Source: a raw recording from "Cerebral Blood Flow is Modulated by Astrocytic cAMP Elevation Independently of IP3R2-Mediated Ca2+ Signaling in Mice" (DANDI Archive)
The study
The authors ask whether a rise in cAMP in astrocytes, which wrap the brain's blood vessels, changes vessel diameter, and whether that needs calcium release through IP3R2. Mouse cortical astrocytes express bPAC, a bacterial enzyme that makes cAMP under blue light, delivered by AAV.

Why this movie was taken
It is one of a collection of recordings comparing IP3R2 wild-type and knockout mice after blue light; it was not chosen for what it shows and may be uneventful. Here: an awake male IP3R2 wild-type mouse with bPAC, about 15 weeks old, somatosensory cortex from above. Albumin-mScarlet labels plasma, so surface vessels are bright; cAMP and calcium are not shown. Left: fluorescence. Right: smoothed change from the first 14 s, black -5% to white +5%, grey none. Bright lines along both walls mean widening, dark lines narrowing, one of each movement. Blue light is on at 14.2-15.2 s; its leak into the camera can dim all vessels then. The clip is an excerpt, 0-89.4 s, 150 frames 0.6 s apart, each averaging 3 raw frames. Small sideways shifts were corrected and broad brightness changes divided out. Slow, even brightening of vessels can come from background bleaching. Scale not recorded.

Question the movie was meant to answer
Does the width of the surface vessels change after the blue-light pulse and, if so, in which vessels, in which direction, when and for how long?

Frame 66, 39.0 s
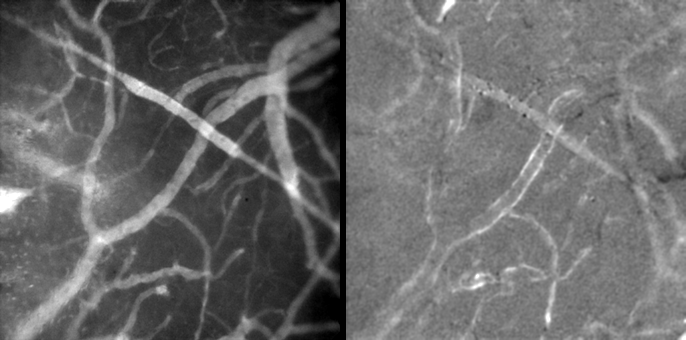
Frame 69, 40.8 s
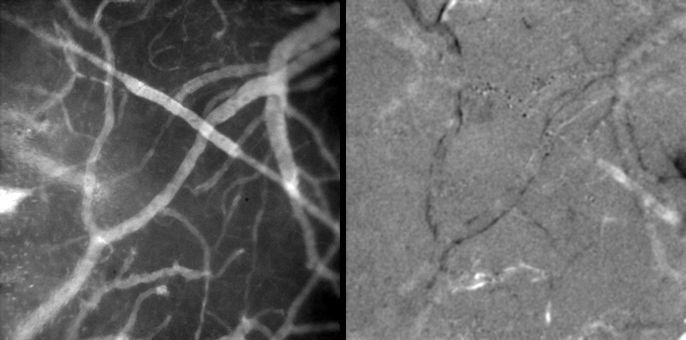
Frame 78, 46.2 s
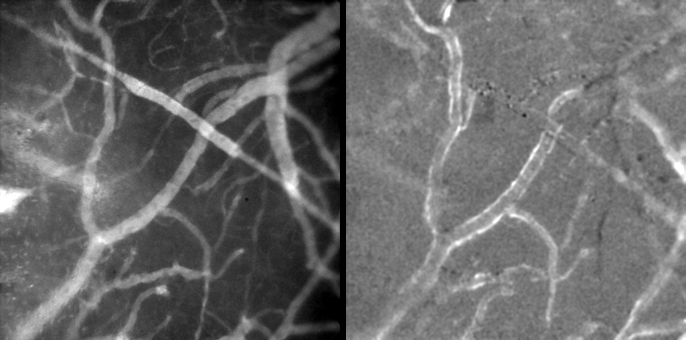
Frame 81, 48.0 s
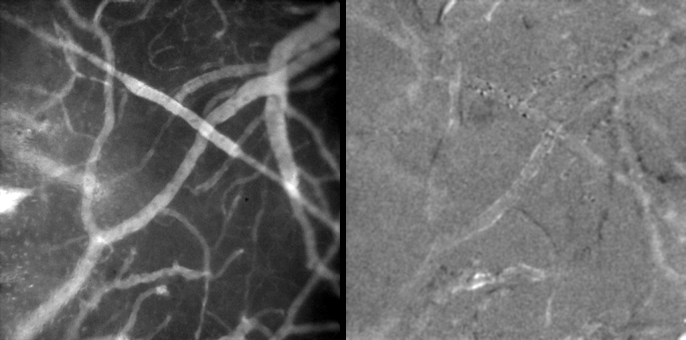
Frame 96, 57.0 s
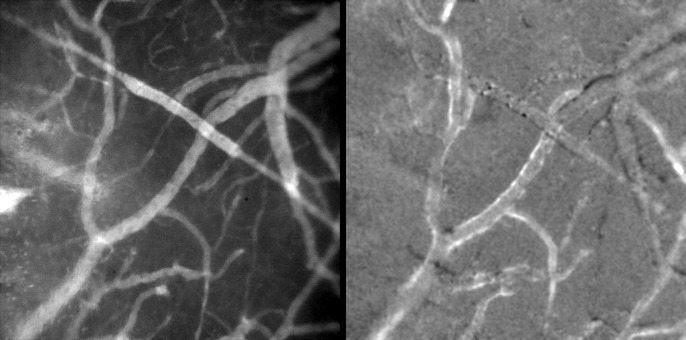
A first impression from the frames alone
The distal end of the thin artery stays open while the rest of the same branch constricts. After the first large dilation a short bright segment remains at the branch's lower end (39.0-43.2 s). After the second it is very bright at 60.6-68.4 s, exactly while the branch above it is dark-walled. It then fades but is still traceable at 73.8-81.6 s. The notes gave about 15% widening at 60.6 s but did not follow this persistence. Tone is therefore not uniform along one arteriole, if this is the same vessel. The part that lags is where the arteriole probably turns toward the tissue, where astrocyte endfeet begin, so this is the most suitable arterial place to look for a lasting astrocyte influence. A depth shift or overlap with another vessel is a serious alternative.

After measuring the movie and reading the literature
A narrow vessel stretch stays bright after dilation
In one awake mouse, a narrow stretch at the far end of a thin brain-surface artery brightened with each of three separable widenings of the artery, one of them before the blue light, and stayed bright for several seconds after the stretch just upstream had returned to its earlier width, although whether it was really held open could not be measured.

What could not be shown comes first. The reader said the end of the thin artery stays open while the rest constricts. Neither half is fully secured. The neck's fitted width at 65-70 s is within noise of its value before the second dilation, and the vessel upstream has returned to baseline rather than constricted strongly. What certainly persists is plasma brightness.

That persistence is real. The stretch is narrow and dim at rest, begins where a fine capillary leaves, and leads to a steady brighter end at the frame edge. In 3 of 3 isolated widenings of the upstream segment, at 6, 35 and 59 s, it kept 55%, 82% and 85% of its gain 3-5 s later, against 1%, 20% and 25% just upstream. Seven usable comparison regions on other vessels kept at most 35% in any of them. Half-recovery took about 7 and 12 s after the peak, against 1-2.5 s in the segment above.

Measurements against a simple slow valve also exist. Three small later dilations left no net gain, three others overlap too much to judge, and after 46.8 s the neck fell together with the artery. Successive openings therefore do not clearly add up.

Could handling have made it? Averaging three raw frames spans 0.6 s and cannot create a tail of seconds. Dividing out broad brightness should also have altered the side capillary, which stayed within 3%. Resizing blurs width, and one-photon imaging sums over depth, so true diameter and overlap remain open. The first 14 s contain a dilation, which biases the reference and makes later walls look dark. The excerpt cuts off the last recovery and hides earlier spontaneous events.

The suggested astrocyte link is not supported. One of the three events precedes the light, and there the neck stayed about 38% brighter after the upstream segment had returned. It is a single weak event, but it is the reader's own refuting condition. No astrocyte signal and no no-light trial are available.

A high-tone narrow segment that recloses slowly is the best guess, resembling precapillary sphincters (PMC6971292) and slower downstream kinetics (PMC9481242). Red-cell redistribution combined with slight widening is a serious rival. No counterpart appeared in 5 other movies, of which only 2 had suitable dilations. The claim covers one vessel in one mouse. Two-photon stacks and red-cell line scans in no-light trials would decide it. The source paper could not be opened.

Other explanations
1. Plasma/red-cell redistribution, alone or with modest widening (about 0.22). FOR: brightness persists while late width in neck B is unchanged within noise. Full red-cell loss at an assumed hematocrit near 0.4 gives about 1.7x; with 20% widening about 2.4x (inference), not far from 2.4-3.2x. AGAINST: alone it does not explain peak width or 3.2x. No red-cell data.
2. Passive filling and slow elastic recoil of a thin-walled or collateral segment (about 0.14). FOR: slow decay, steady end bulb. AGAINST: no direct test.
3. Astrocyte cAMP or endfoot effect as main cause (about 0.04). FOR: both large events follow the light. AGAINST: they come about 20 and 43 s later; a pre-light event shows the lag (retained 0.55 v 0.01); the movie shows no astrocyte signal.
4. Focus, motion, overlapping vessel or display processing (about 0.05). AGAINST: stable centre, unchanged side capillary and end bulb, present in left-panel intensity. Overlap in depth is not excluded.

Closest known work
Nearest: PMC6971292 (opened passages). Precapillary sphincters: narrow neck, often a bulb beyond, about 34% dilation, larger than neighbours. Same: narrow resting neck with the largest relative response. Differs: located on penetrating-arteriole branches; it reports an undershoot 20-30 s after stimulation, whereas this neck stays bright. What is left as new: only the outlasting brightness of such a narrow stretch over the vessel just above it, in one vessel.
PMC9481242 (opened passages): constriction fast in penetrating arterioles, slower and smaller in transitional and capillary segments. Same: slower kinetics downstream. Differs: imposed constriction, not recovery.
PMC8270975 (opened passages): onset timing varies along arbors. Passages read did not describe this persistence.
PMC9780254 (opened passages): astrocyte calcium supports late dilation in sustained stimulation; different stimulus and signal.
PMC12634987 (opened, the words searched hit only references; abstract): sphincters widen about 30% in seconds.
PMC10487464 (abstract only): Opto-Gq astrocyte activation and diameter.

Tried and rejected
Half-maximum widths failed at the crossing and side branch; restricted Gaussian fits were used. A low-pass model of the upstream trace fits neck B at R2 0.87 with tau 12 s versus 0.32 for no lag, but tau is unconstrained before the light. Retention ratios for overlapping or decaying events take meaningless values and were not used as support. The tile map in other movies is unreliable where no isolated large dilation occurs: many slow tiles in 421 and 413. The nearby horizontal vessel drifts brighter on its own and was excluded.

